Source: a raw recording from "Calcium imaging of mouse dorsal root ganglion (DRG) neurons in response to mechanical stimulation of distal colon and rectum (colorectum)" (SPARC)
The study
The authors record DRG neurons in an ex vivo mouse preparation with the colorectum still attached, to characterise how colorectal afferents respond to mechanical and chemical stimuli and where their cell bodies lie.

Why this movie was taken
It is one of many recordings across ganglia, mice and stimuli, not chosen for what it shows. It films the L1 DRG of a male mouse (23.8 weeks, saline group). VGLUT2 sensory neurons express GCaMP6f, brighter when calcium rises; widefield. The stimulus, read from the file name, is probably graded colorectal distension (15 to 60 mmHg); onset times are not recorded. Only a small share of a ganglion's neurons serve the colon. Top: fluorescence as deposited, reduced in size. Bottom: same field, aligned, showing each spot's rise over baseline relative to its surroundings (black none, white 4%), lightly smoothed; it hides field-wide changes, and focus shifts, movement or debris can light it up. Rings or crescents there when tissue shifts are probably dust. 175 frames, 0 to 34.8 s, one kept in 12, so brief events may be missed. Scale not recorded; the record's pixel size and frame rate do not fit this file.

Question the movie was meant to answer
Do any neurons in this ganglion change their calcium signal during the stimulus, and if so where and when?

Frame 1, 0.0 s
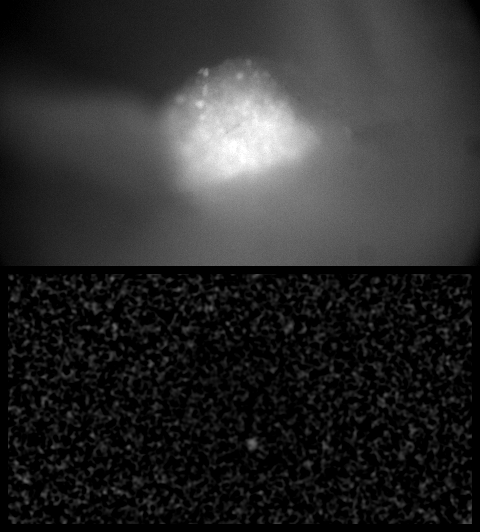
The L1 dorsal root ganglion is a packed cluster of sensory cell bodies, each with one axon that splits into a branch to the periphery and a branch to the spinal cord. In this preparation, the few neurons serving the colorectum still have their endings in the gut wall. In such afferents, stretch opens mechanically gated channels, and if the endings depolarise enough, spikes travel to the ganglion. Spikes that invade the soma open voltage-gated calcium channels, and GCaMP6f brightens as it binds the calcium, rising quickly and decaying over a second or so. Graded distension, the probable stimulus, would test which somata are recruited and at what pressure.

For now the ganglion looks largely quiet. Its resting GCaMP6f glow is strong because many VGLUT2 neurons overlap in depth; single somata stand out only along the thinner, rounded margin. A few there are brighter, which could mean more indicator, higher resting calcium or poor health, so brightness alone is not activity. In the change map, one soma-sized spot sits slightly above the noise near the opposite, straighter margin. It may be a neuron with mildly raised calcium, but at a steep brightness edge a small shift could do the same; its time course should help decide.

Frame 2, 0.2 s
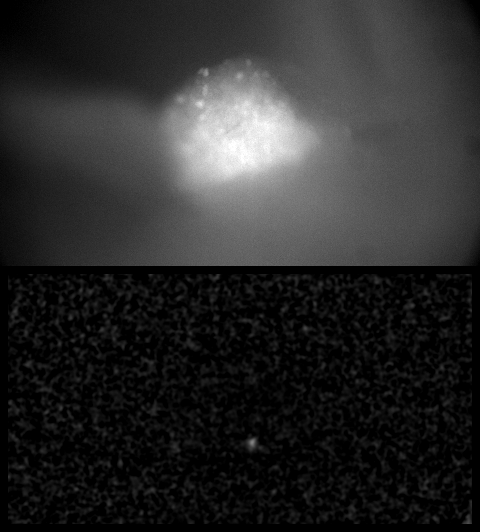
The same small spot near the straighter margin is still above baseline 0.2 s later. It looks slightly stronger and better defined, while the speckle around it has changed pattern and dimmed. Random noise would not be expected to hold its place like this, so one neuron with raised calcium becomes more plausible. A shift of the whole ganglion would tend to light a longer stretch of that edge, and it does not, though a local movement or a speck of dust remains possible.

If it is a neuron, its calcium was already up when the recording began, so the frames do not show what started it. Ongoing firing is as good a guess as distension. Persistence over 0.2 s says little about firing, because GCaMP6f would still be glowing from spikes fired just before. No other soma rises above the noise, so there is no sign yet of wider recruitment.

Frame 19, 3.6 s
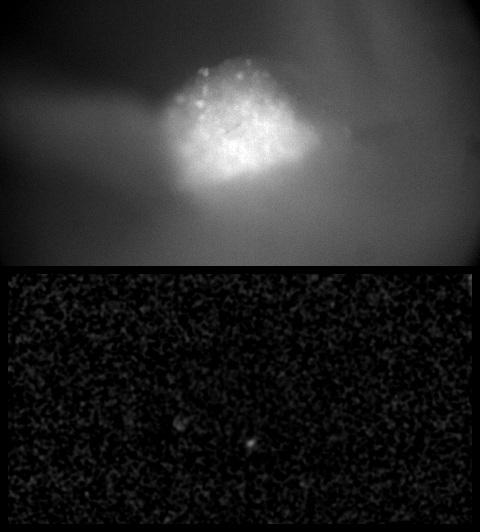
The candidate neuron near the straighter margin has held its signal for more than three seconds, with no clear decay or stepwise rise. A single burst before the recording would largely have faded by now, since GCaMP6f signals usually decay within a second or so. If this is a neuron, its calcium is therefore being sustained, probably by ongoing firing or by slow clearance in a stressed cell. Such steadiness also suits a fixed speck or a slight lasting displacement, so persistence no longer favours a neuron as strongly as I suggested.

A weaker, diffuse patch also shows at the corner between the straighter margin and the side facing the broad, dim nerve-like trunk. It is above the noise for much of 0.4 to 2.4 s and gone by 3.4 s. It stays roughly in one place, so a weakly active, out-of-focus cell is possible, but its edge is ragged and slight movement could do the same.

At 3.6 s another faint patch appears further along the side facing the trunk. I would not call it recruitment yet, because it is crescent-shaped, which can mean dust or tissue movement. A responding soma should brighten in one place and then decay. No other neuron stands out, so there is still no sign of a broad distension response.

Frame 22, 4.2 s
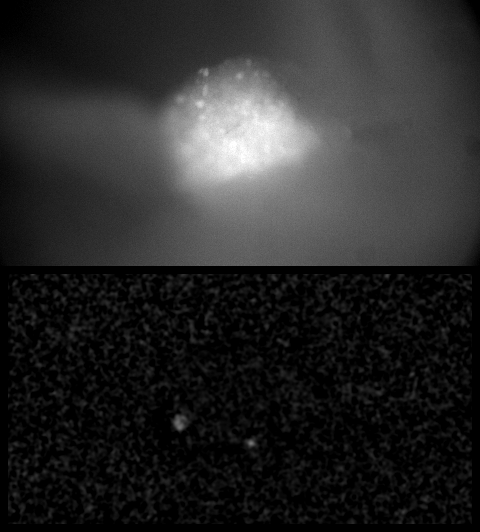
A second neuron is probably raising its calcium at the side of the ganglion facing the nerve-like trunk. Over 0.6 s its signal strengthens steadily in one place and fills from a faint crescent into a compact, soma-sized disc. That fits a cell body better than dust, so I now think I leaned too far toward an artefact at 3.6 s. A slow local shift or focus change at this margin could still mimic it, but the rest of the edge does not light up.

GCaMP6f usually reports a single spike with a faster rise than this, so the climb would suit repeated spikes whose calcium adds up before it is cleared. The change is only a few per cent at most, perhaps because out-of-focus glow dilutes it. Rising pressure in the colon could drive such firing, but without an onset time spontaneous activity is equally possible.

The first candidate stays lit, at most slightly weaker, so the two do not rise together.

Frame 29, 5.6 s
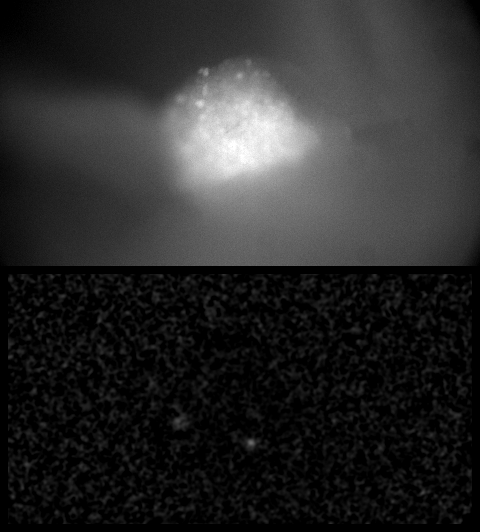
The neuron facing the nerve-like trunk is probably clearing calcium after a short bout of firing. Its soma-sized signal holds near its 4.2 s level until about 4.8 s, then dims in place to a faint, patchy remnant by 5.6 s. A rise over some 0.6 s, a brief plateau and then a fall is the course I said a responding soma should follow, so a neuron now looks more likely than dust or a lasting shift. A local movement that relaxes could still do this.

As spikes slow or stop, pumps and mitochondria would take up the calcium and GCaMP6f would release it, so the dimming lags the firing. If this is a response to distension, it is transient: an afferent that adapts, or a brief contraction of the gut wall, could produce it. Spontaneous firing fits equally well.

The first candidate stays lit as its neighbour fades, so the two signals lack a shared time course. No further soma joins.

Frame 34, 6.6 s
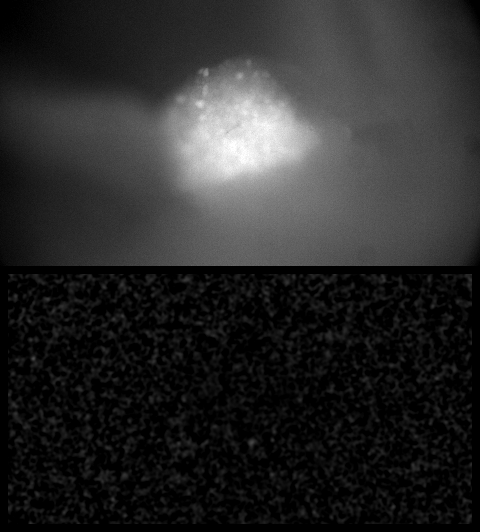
Both candidate neurons are now probably returning toward resting calcium. The one facing the nerve-like trunk finishes first: its remnant is barely above the noise by 6.0 s and lost in it from about 6.2 s, so the whole episode lasted roughly two to three seconds. As it fades, a faint second patch shows briefly beside it along the same margin. That could be noise or a neighbouring cell, but a slight tissue shift could also produce it, which tempers my confidence that this was a neuron.

The neuron near the straighter margin stays distinct at first, then dims in place to a weak trace by 6.6 s. A fixed speck should not fade like this, so falling calcium is now more likely, perhaps because sustained firing slowed. The two declines overlap, so easing gut tension could underlie both, but so could relaxing movement or focus. No other soma is recruited.

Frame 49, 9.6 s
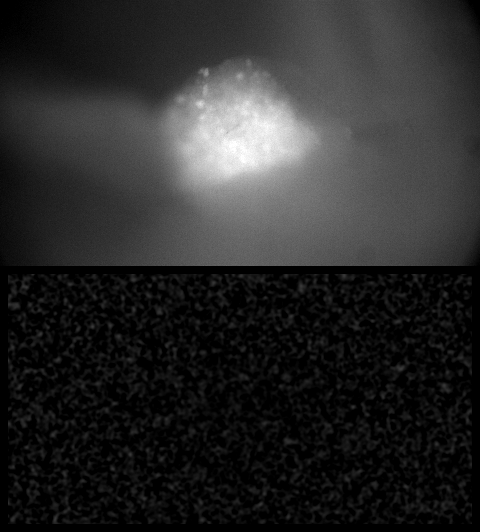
The ganglion is probably settling back to its resting state. The neuron near the straighter margin keeps dimming after 6.6 s; a trace remains to about 7.6 s and is close to the noise by 8.0 s. Its fall from about 5.4 s therefore spreads over some two and a half seconds, slower than GCaMP6f alone would usually give after an abrupt stop. Firing that tails off, or slow calcium clearance, would fit. It does not brighten clearly again by 9.6 s. Fading in place like this makes a fixed speck less likely still, though a small displacement that relaxes slowly would also look like this.

At the corner facing the nerve-like trunk, a weak, diffuse patch brightens between about 6.8 and 7.8 s and is gone by 8.2 s. It lies where a similar patch showed in the first two seconds, and briefly at 5.8 s. Coming back to one place and going out again suits a weakly active, out-of-focus cell better than noise does. Its ragged form, so close to the edge, still leaves slight movement possible.

From 8.2 s no neuron stands out clearly. Either no effective stretch is reaching these afferents, or their responses are too small or too deep to detect. The quiet gives a fairly clean reference for any later response.

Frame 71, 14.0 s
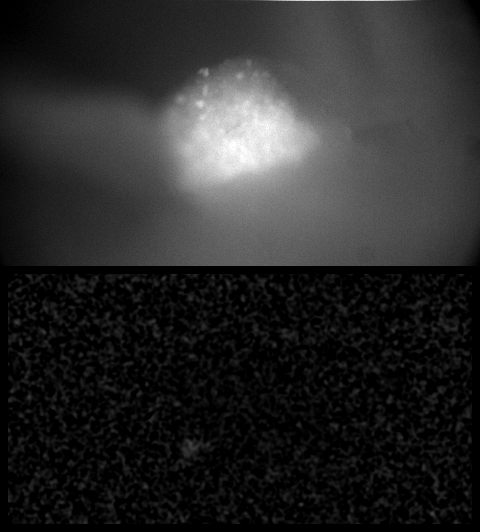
A soma near the corner where the ganglion's straighter margin meets the side facing the nerve-like trunk is probably raising its calcium. The weak patch that has come and gone at this corner shows again at about 10.4 to 11.0 s, no stronger than before. After roughly two seconds of quiet, a signal starts at about 13.0 s slightly further along the straighter margin, is clear and roughly soma-sized by 13.4 s, peaks near 13.6 s and is still up at 14.0 s. A rise over about 0.6 s again suits several spikes adding up faster than the cell clears their calcium. Its centre lies more than a soma's width from the neuron that lit up at 3.6 to 5.6 s, so this is probably a different cell. The weaker corner patch lies between them and could be another neighbour.

The signal is ragged, with a streak toward the ganglion's interior, so local movement remains possible, although the ganglion as a whole stays still. No other soma joins; whether this signal decays in place will be informative.

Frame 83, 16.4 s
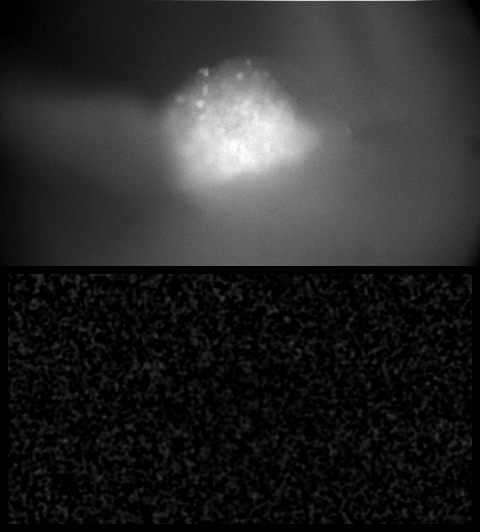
The soma near the corner facing the nerve-like trunk has probably finished its bout of firing and cleared its calcium. Its signal holds in roughly the same place until about 15.0 s, dims from 15.2 s, leaves at most a trace at 15.6 s and is lost in the noise from about 16.2 s. The episode therefore lasts some three seconds, close to the earlier one on the side facing the trunk. The two sites are too far apart to be one soma, so the likeness suggests two neurons each firing a short bout rather than one neuron bursting repeatedly.

The signal goes out where it came on, with no drift and no matching dark patch beside it, which argues weakly against a shift as its cause. A slight local movement is still possible, especially as the patch stays ragged. Other neurons show no convincing rise, so this looks more like isolated activity than broad recruitment by distension, although a colonic afferent could respond alone.

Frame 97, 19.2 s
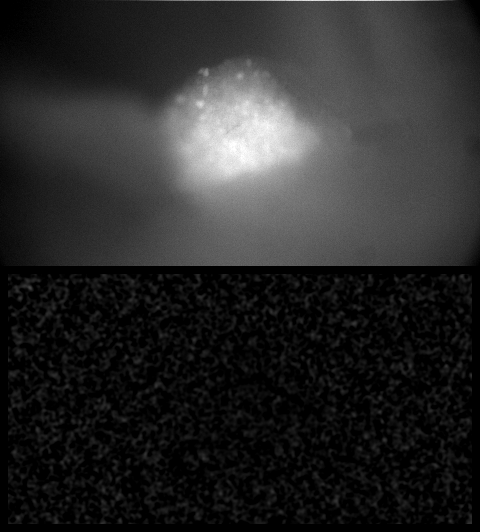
The ganglion stays quiet: from 16.4 to 19.2 s no soma rises above the noise, and the sites that lit up earlier remain dark. Flicker is weakest over the bright ganglion, so a signal as large as the earlier ones should have shown, although brief firing between the kept frames, or firing in deep cells, could be missed.

The neuron near the corner has therefore probably not resumed strong firing. This quiet does not rule out a distended gut. L1 receives colonic afferents through the splanchnic nerves. There, muscular afferents are a small minority and adapt faster than their pelvic counterparts, and mesenteric afferents often respond only to noxious pressures and adapt rapidly (PMC6288476). Either no effective stretch is reaching endings that belong to visible cells, or any responders have adapted or lie below their threshold.

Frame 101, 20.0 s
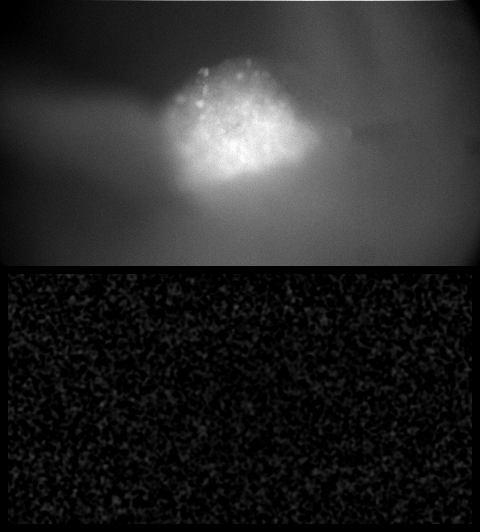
The ganglion shows no clear new activity over these 0.8 s. Any VGLUT2 neurons that are firing are doing so too sparsely, or too deep, to lift GCaMP6f above the noise. At 19.8 and 20.0 s there may be a very faint patch in nearly the same place, toward the corner facing the nerve-like trunk. It is no stronger than the flicker around it, so I would not call it calcium entry yet. The second episode began with similarly weak flickers, but so would any noise; if a neuron there is starting to fire, the patch should strengthen and fill out in place over the next half second or so.

The site near the straighter margin stays dark, and no other soma joins, so there is still no sign of recruitment by distension.

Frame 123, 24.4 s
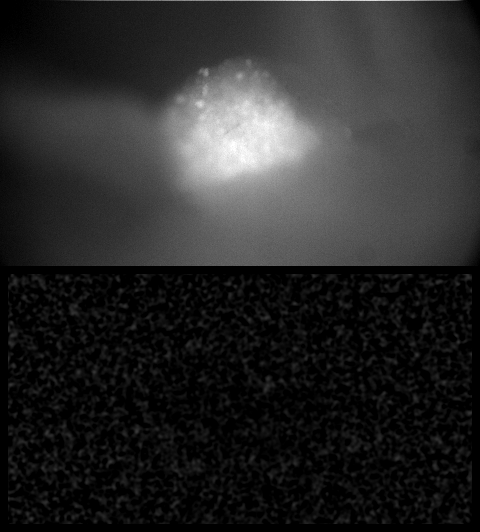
A neuron within the ganglion, toward the tapered end away from the trunk, has probably raised its calcium and is keeping it up. Its signal emerges at about 21.0 s, becomes a faint, roughly soma-sized patch peaking near 22.4 s, then sags to a lower level that it still holds at 24.4 s. The rise is under one per cent, so single moments look like flicker, but it stays in one place for over three seconds. Overlying glow or depth would dilute a GCaMP6f signal to this size.

A climb over a second or more followed by a plateau suits sustained low-rate firing, or slow clearance, better than a single short burst. Distension could drive such firing, and spontaneous activity could as well. The site lies inside the ganglion, with no matching dark patch beside it, so a simple shift is an unlikely cause; a local focus change is harder to exclude.

The very faint patch near the corner facing the trunk fails to strengthen or fill out and is lost in the flicker by 20.8 s, so it was probably noise. The site near the straighter margin also stays dark. One cell is active, and there is still no broad recruitment.

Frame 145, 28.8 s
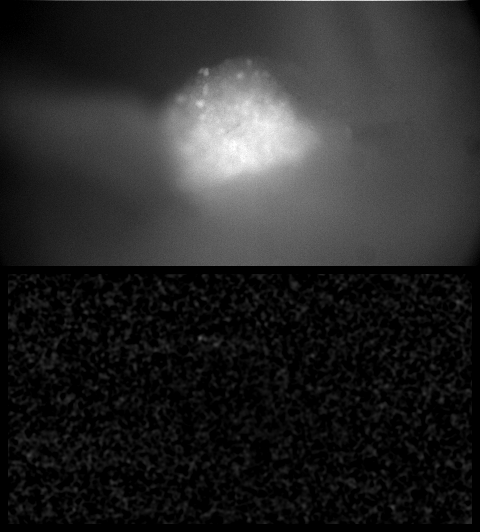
The neuron toward the tapered end is probably winding down a long bout of activity. Its weak signal is still up at 24.6 s, declines slowly in place through 26.6 s and is close to the noise from about 28.2 s. From its start at about 21 s the episode lasts some seven seconds. So slow a fall outlasts what GCaMP6f usually shows after a burst, so spikes that continue at a falling rate, or slow calcium clearance, are more likely. An adapting afferent could behave this way, and so could a spontaneously active cell.

Among the separate bright somata on the rounded margin, faint flickers appear from about 25.2 s, fall back near 27.4 s, then return as streaks at 28.0 s and as a small spot with a fainter trail at 28.8 s. At 25.2 to 25.6 s, patches also flash outside the ganglion, beyond this margin, so drifting debris or slight movement is involved at least at first. These somata contrast sharply with their surroundings, and a tiny displacement would produce such streaks, so I think movement is more likely than firing here. A real response should settle into one soma and decay there.

The earlier sites near the trunk and straighter margin stay dark, so no broad recruitment by distension is evident.

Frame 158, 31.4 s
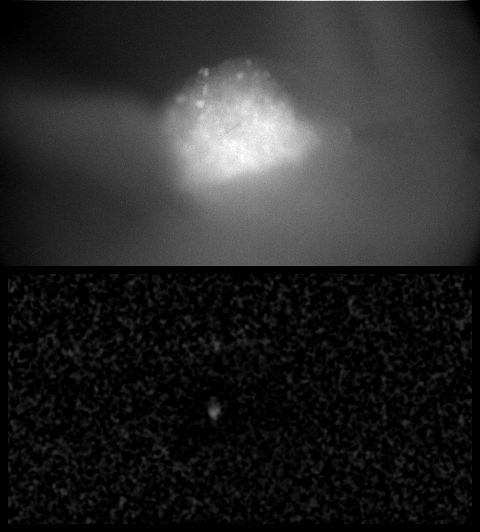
A neuron inside the ganglion, in the half toward the nerve-like trunk, has probably begun a bout of firing. Its site is silent at 30.6 s, faintly lit at 31.0 s and clearly bright in the same place by 31.4 s, as a compact, roughly soma-sized signal. This is one of the more convincing rises so far, because it lies away from the ganglion's edges, where small shifts mislead most, although a local focus change or drifting debris remains possible. The rise over at most 0.8 s suits a short burst of spikes opening calcium channels in the soma. Distension could have triggered it, but one cell without an onset time cannot separate that from spontaneous firing.

On the rounded margin, the tiny spot stays put until about 30.0 s and is lost by 30.6 s, then faint patches reappear at shifting positions. Sparse firing is possible, but slight movement among those bright somata is at least as likely. Recruitment still looks limited to single cells.

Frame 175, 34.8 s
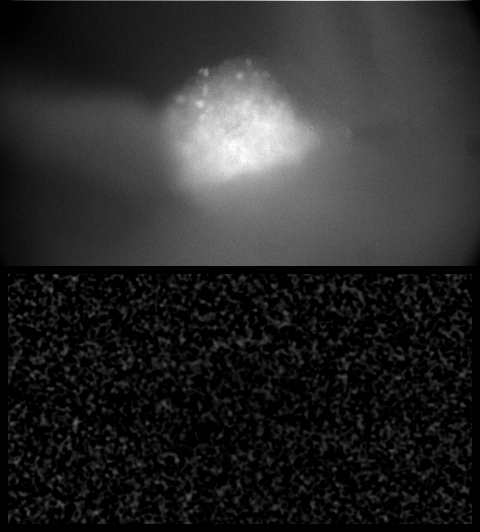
The neuron inside the ganglion has probably ended its main bout of firing and cleared most of its calcium. Its soma-sized signal dims in place, clearly weaker by 32.0 s and near the noise by 32.8 s. It then brightens weakly again at the same spot, peaking at about 33.4 to 33.6 s, before falling back by about 34.0 s. A fast rise, a decay over about a second and no drift are what GCaMP6f would show as spikes stop and the cell pumps calcium out, which makes debris or a focus change less likely. The second, smaller rise suits a few more spikes better than slow clearance, though it is weak.

The streaks among the bright somata on the rounded margin never settle into one cell, so slight movement is now the better explanation. Flicker rises across the whole field at 34.8 s, so weak signals could be hidden there.

Over the recording, a few somata probably fired at different times, some for one to three seconds and others for longer, notably the one near the straighter margin and the weak one toward the tapered end. Without onset times, these could be colonic afferents or spontaneously active cells, and nothing shows broad recruitment by distension.

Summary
The L1 ganglion houses sensory somata whose axons link peripheral tissue, including colon for a few, to the spinal cord. Spikes that invade a soma open voltage-gated calcium channels; GCaMP6f brightens, then dims as the cell clears calcium.

The ganglion stayed mostly quiet, with five local rises that were probably single neurons. One near the straighter margin was lit at the start, held until about 5.4 s, then faded to near the noise by 8 s. A second, facing the nerve-like trunk, rose from about 3.4 s, held until 4.8 s and was nearly lost by 6.2 s. A third, at the nearby corner, rose from 13.0 to 13.6 s and was gone by about 16.2 s; it lies more than a soma's width from the second, so it is probably a different cell. A fourth, toward the tapered end, rose weakly from about 21 s, peaked near 22.4 s and lasted until about 28 s. A fifth, inside the ganglion, rose from 31.0 to 31.4 s, faded by 32.8 s and brightened weakly again near 33.5 s. A weaker corner patch came and went at about 1 to 2, 7 to 8 and 11 s. No broad recruitment appeared.

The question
The movie answers this partly. A few neurons probably changed their calcium signal: near the straighter margin (0.0 to 8 s), facing the trunk (3.4 to 6.2 s), at the corner (13.0 to 16.2 s), toward the tapered end (21 to 28 s) and inside the ganglion (31.0 to 32.8 s). All are rises of about three per cent or less, and the tapered-end one is under one per cent. The inside site is the most convincing, because it is compact, away from the edges and decays in place. In two other recordings of this ganglion, one probably of distension and one of mucosal shear, the inside, corner and tapered-end positions light up again, which supports neurons rather than passing debris. Whether the rises here occurred during distension cannot be told, because onset times are missing. Weak, deep or brief firing could be missed.

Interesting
1. Two sites kept their signal up for about seven seconds or more, near the straighter margin and toward the tapered end, while the trunk-side, corner and inside bouts lasted roughly two to three. This could reflect sustained versus burst firing, or slow calcium clearance. Confidence is low to moderate, since the first onset was not filmed and the second signal is weak. Recording spikes from those somata during imaging would separate these.

2. The probable neurons were mostly active at different times, and the inside and corner sites lit up at other moments in the other distension recording and also during shear. That suggests spontaneous or loosely linked firing, unless the stimulus started at different times. The tapered-end cell is the exception: it rose at about 21 s in both distension recordings but some 5 s later under shear. Earlier work with this method used 15, 30, 45 and 60 mmHg steps of 5 s each (PMC6513768), so a threshold crossed at a late step is possible. Confidence is low. Repeated trials with logged pressure and unstimulated controls would test it.

3. The brightest separate somata on the rounded margin showed no convincing transient, only shifting streaks that look like slow drift. They may carry more indicator, hold high resting calcium or be damaged. I am fairly sure no large transient occurred, unsure of the cause. A depolarising challenge, a viability dye and ratiometric calcium imaging would help.

